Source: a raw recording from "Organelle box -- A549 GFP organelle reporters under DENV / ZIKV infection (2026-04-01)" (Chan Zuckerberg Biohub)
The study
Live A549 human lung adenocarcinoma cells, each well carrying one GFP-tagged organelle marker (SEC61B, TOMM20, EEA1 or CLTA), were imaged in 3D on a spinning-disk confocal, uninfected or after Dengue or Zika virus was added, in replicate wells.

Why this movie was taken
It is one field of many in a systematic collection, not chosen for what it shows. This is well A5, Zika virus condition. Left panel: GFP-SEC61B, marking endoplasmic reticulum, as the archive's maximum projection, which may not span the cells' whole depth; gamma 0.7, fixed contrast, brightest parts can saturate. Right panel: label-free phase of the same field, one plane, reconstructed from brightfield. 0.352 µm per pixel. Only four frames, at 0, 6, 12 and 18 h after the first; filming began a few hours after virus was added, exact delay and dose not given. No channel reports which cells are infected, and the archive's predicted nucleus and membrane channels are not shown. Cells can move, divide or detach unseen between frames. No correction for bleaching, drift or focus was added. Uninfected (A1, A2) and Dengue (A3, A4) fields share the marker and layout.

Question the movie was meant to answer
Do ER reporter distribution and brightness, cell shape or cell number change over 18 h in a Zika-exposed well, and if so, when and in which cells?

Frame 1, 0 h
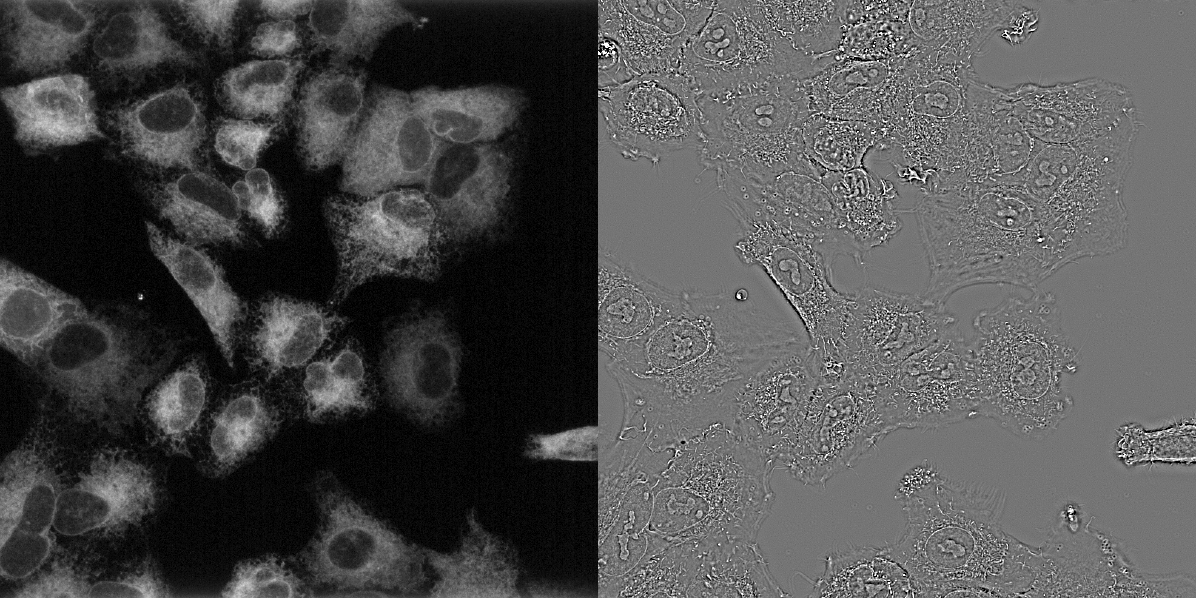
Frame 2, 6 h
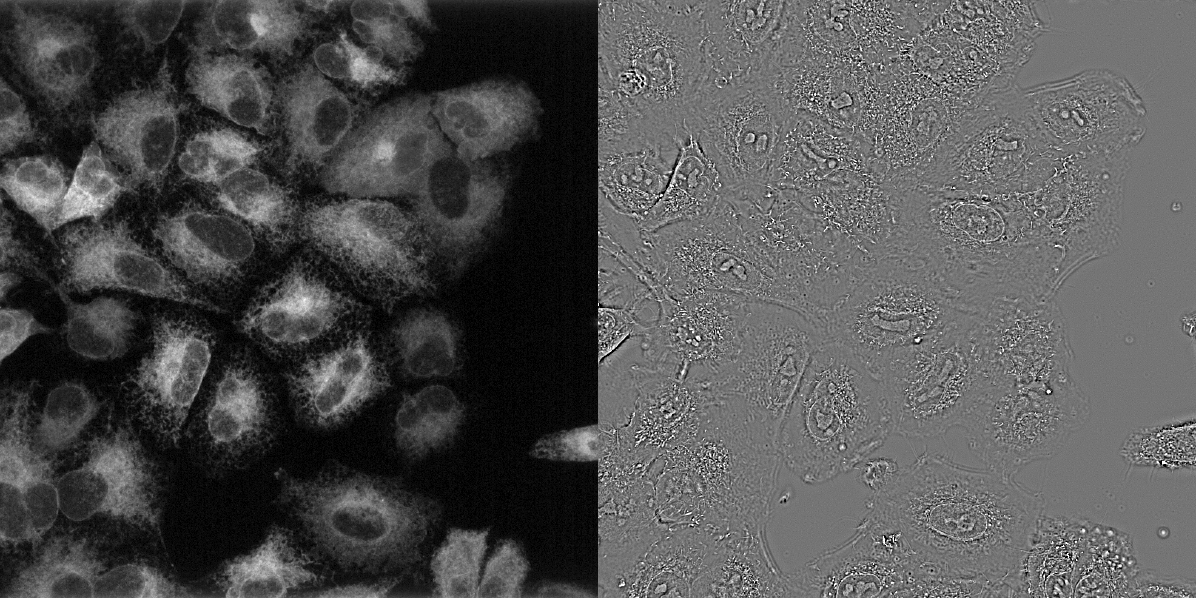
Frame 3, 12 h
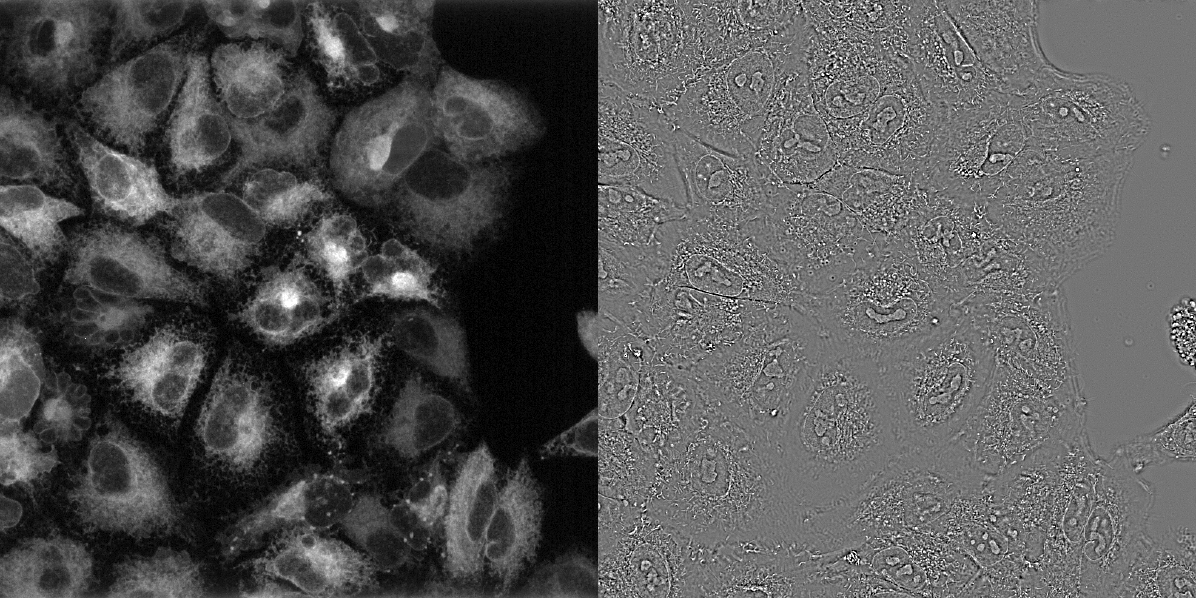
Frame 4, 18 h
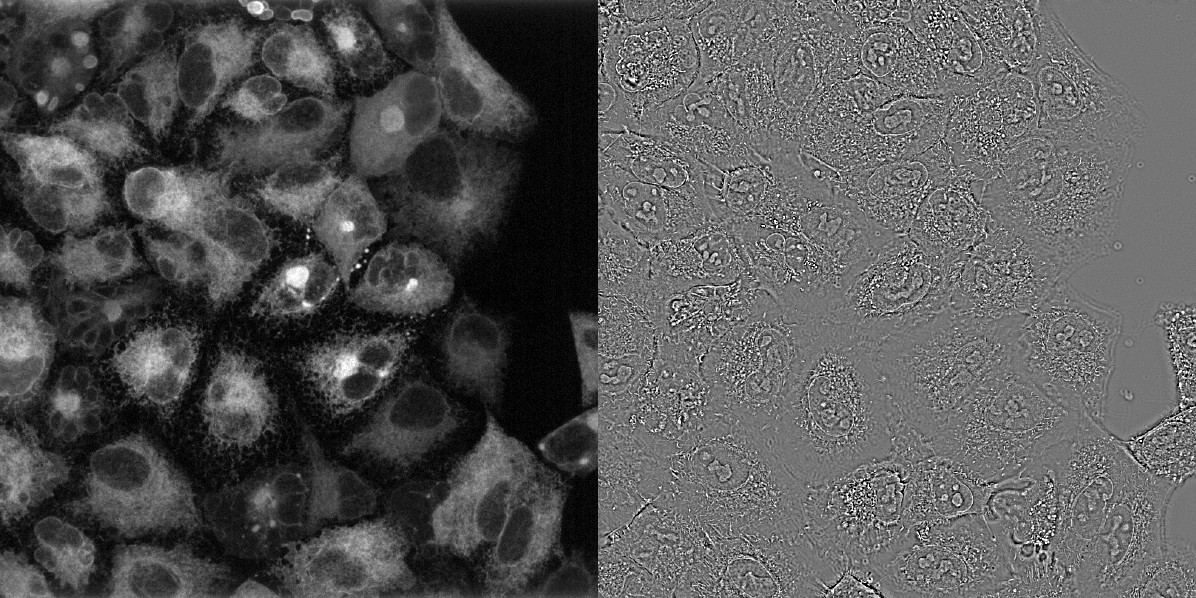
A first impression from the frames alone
A smooth nuclear outline gives way to a rosette of ER-rimmed petals that extends round a SEC61B core between 12 and 18 h. At 6 h this cell has one smooth, SEC61B-rimmed nucleus with ER massed to one side. At 12 h many narrow, rimmed compartments fan from one side of a small ER core. At 18 h they extend much further round a denser, rounder core. If the petals are nuclear, the nucleus is being drawn progressively round one organising point, more extremely than the few lobes common in uninfected A549. In other work Zika gathers replication membranes at the microtubule-organising centre, so dynein or microtubule pulling with a weakened lamina is a plausible inference. Mitotic slippage into micronuclei is not excluded, since 6 h is long enough to hide a failed division, although the further change after 12 h favours a process continuing in interphase. ER-derived vacuoles remain a third possibility.

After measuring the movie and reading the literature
Two sister cells' nuclei become petal rosettes
In a Zika-exposed well, two neighbouring cells (2 of 2, probably sisters from one division) each showed one rounded nucleus at 6 h, but by 12 h each had about 8 or more ER-rimmed compartments, probably nuclear lobes, fanned around a clump of ER; no stain shows whether they hold DNA or whether these cells were infected.

What cannot be tested comes first: nothing here labels DNA, lamina, microtubules or virus, and no frame lies between 6 and 12 h. The nuclear identity of the petals, infection of these cells and any pulling force are inferences.

Two dim cells at the left edge of this Zika-exposed field (2 of 2 described) each show one rounded, ER-rimmed nucleus at 6 h. At 12 h each instead has about 8 or more rimmed compartments fanned round a SEC61B core, still present at 18 h. The rims are several times noise, and repeated frames do not explain them. Spread round the core after 12 h holds for one of the two cells. Cores brighten only 7-9% at the peak, and only one becomes rounder.

The cells have a history. One dim cell at 0 h is replaced at 6 h by two smaller cells joined by a phase-dense bridge, so they are probably sisters. Another mitosis before 12 h is then unlikely, but a hidden fault in the first is not excluded. One other pair, born in the same interval, is lobed at 6 h and rounder later: the opposite course, in one pair.

Several results go against a simple reading. Petals of the upper cell cover more area than its earlier nucleus, and phase shows no clear nucleolus in each, so vacuoles remain possible. In another Zika movie many lobes appear in a probable pair within 6 h of division, and one cell is lobed from the first frame, favouring a division origin or baseline lobing there. A core is neither sufficient nor necessary: some cored cells keep smooth nuclei and some many-lobed nuclei lack one. Maximum projection could stack lobes or hide folds at 6 h.

Nuclei with about five or more lobes occur in 3 of 3 other virus-exposed movies and in 1 of 2 uninfected ones; a rosette round a core in 0 of 2 uninfected. Scoring was by eye and partly blind.

The nearest paper opened reports multilobed nuclei under Zika in neural progenitors, ascribed to mitotic catastrophe. Others place the ER core at the microtubule-organising centre beside a bent nucleus or in cytoskeletal cages, and one finds ER clustering unaffected by microtubule drugs. What remains new is one live-filmed pair with rounded nuclei after division and rosettes later. The observation is confirmed; the nuclear, interphase reading is likeliest; the pulling mechanism is untested.

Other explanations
1. Delayed result of a faulty 0-6 h division (mis-segregated chromosomes, small nuclei swelling later): about 20%. For: both probable daughters affected; a many-petalled cell in ZIKV2_3 is in a probable pair formed within the previous 6 h; PMC9093132 ascribes Zika multilobed nuclei to mitotic catastrophe. Against: A and B look smooth at 6 h, though the projection could hide septa.
2. ER-derived vacuoles: about 14%. For: no clear nucleolus per petal in phase; petal area larger than the former nucleus; a Dengue cell has a vacuole-like network beside larger compartments. Against: no other nucleus seen; nuclear intermediates exist.
3. Ordinary lobulation of this line without infection: about 5% for a full rosette, but a real baseline: one five-lobed and many two- or three-lobed nuclei in uninfected wells. Against: 0 of 2 uninfected movies show a rosette round a dense core.
4. Noise, focus or projection: about 1% for the rims existing (several times noise, two frames, two cells). Projection could still superimpose lobes at different heights, make a folded nucleus look like separate petals, or hide folds at 6 h; it cannot be excluded for those points.

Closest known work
Nearest: PMC9093132 (opened). Zika makes multilobed nuclei and micronuclei with lamin B1-rimmed lobules in human neural progenitors from 12 h after infection, reduced by roscovitine and ascribed to mitotic catastrophe; U-2 OS, Vero and HEK293 were much less affected. Same: many enveloped lobes under Zika. Left as new: A549 filmed live, with rounded nuclei seen after division and rosettes later, in one pair.
PMC8699624 (opened): Zika and Dengue gather ER at the centrosome beside a bean-shaped nucleus, in astrocytoma cells; no many-petalled nucleus in passages read.
PMC7354628 (opened): Zika/Dengue alter nuclear pore proteins and envelope; it cites kidney-shaped nuclei and NS3-lamin extrusion sites. No rosette in passages read.
PMC13288479 (opened): Zika-infected A549 cluster replication membranes at the microtubule-organising centre in a vimentin cage, with a microtubule cage round them and the nucleus. No nuclear lobing in passages read.
PMC10754076 (opened): live Zika ER clustering, unaffected by microtubule drugs; nuclear lobing not found in passages read.
PMC12611788 (opened): microtubule forces damage lamin-deficient heart-cell nuclei; no virus.
PMC13517270, PMC12968617 (opened): no nuclear-shape result found.

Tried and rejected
Automatic watershed petal counts and areas: contaminated by neighbours and gaps; only A at 12 h is used, as a rough check, and it came out larger than the 6 h nucleus. Rosette extending in both cells: true for 1 of 2. Petals increasing in number after 12 h: not shown. Much denser core: peak rises only 7-9%. Phase nucleoli as proof of nuclear petals: inconclusive. Many-lobed nuclei as infection-specific: rejected by an uninfected cell with about five lobes. Core as sole cause: rejected by cored cells with smooth nuclei and many-lobed cells without a dense core. No frequency comparison: few fields, partly blind. The final search was refused and PMC5340982 could not be opened.

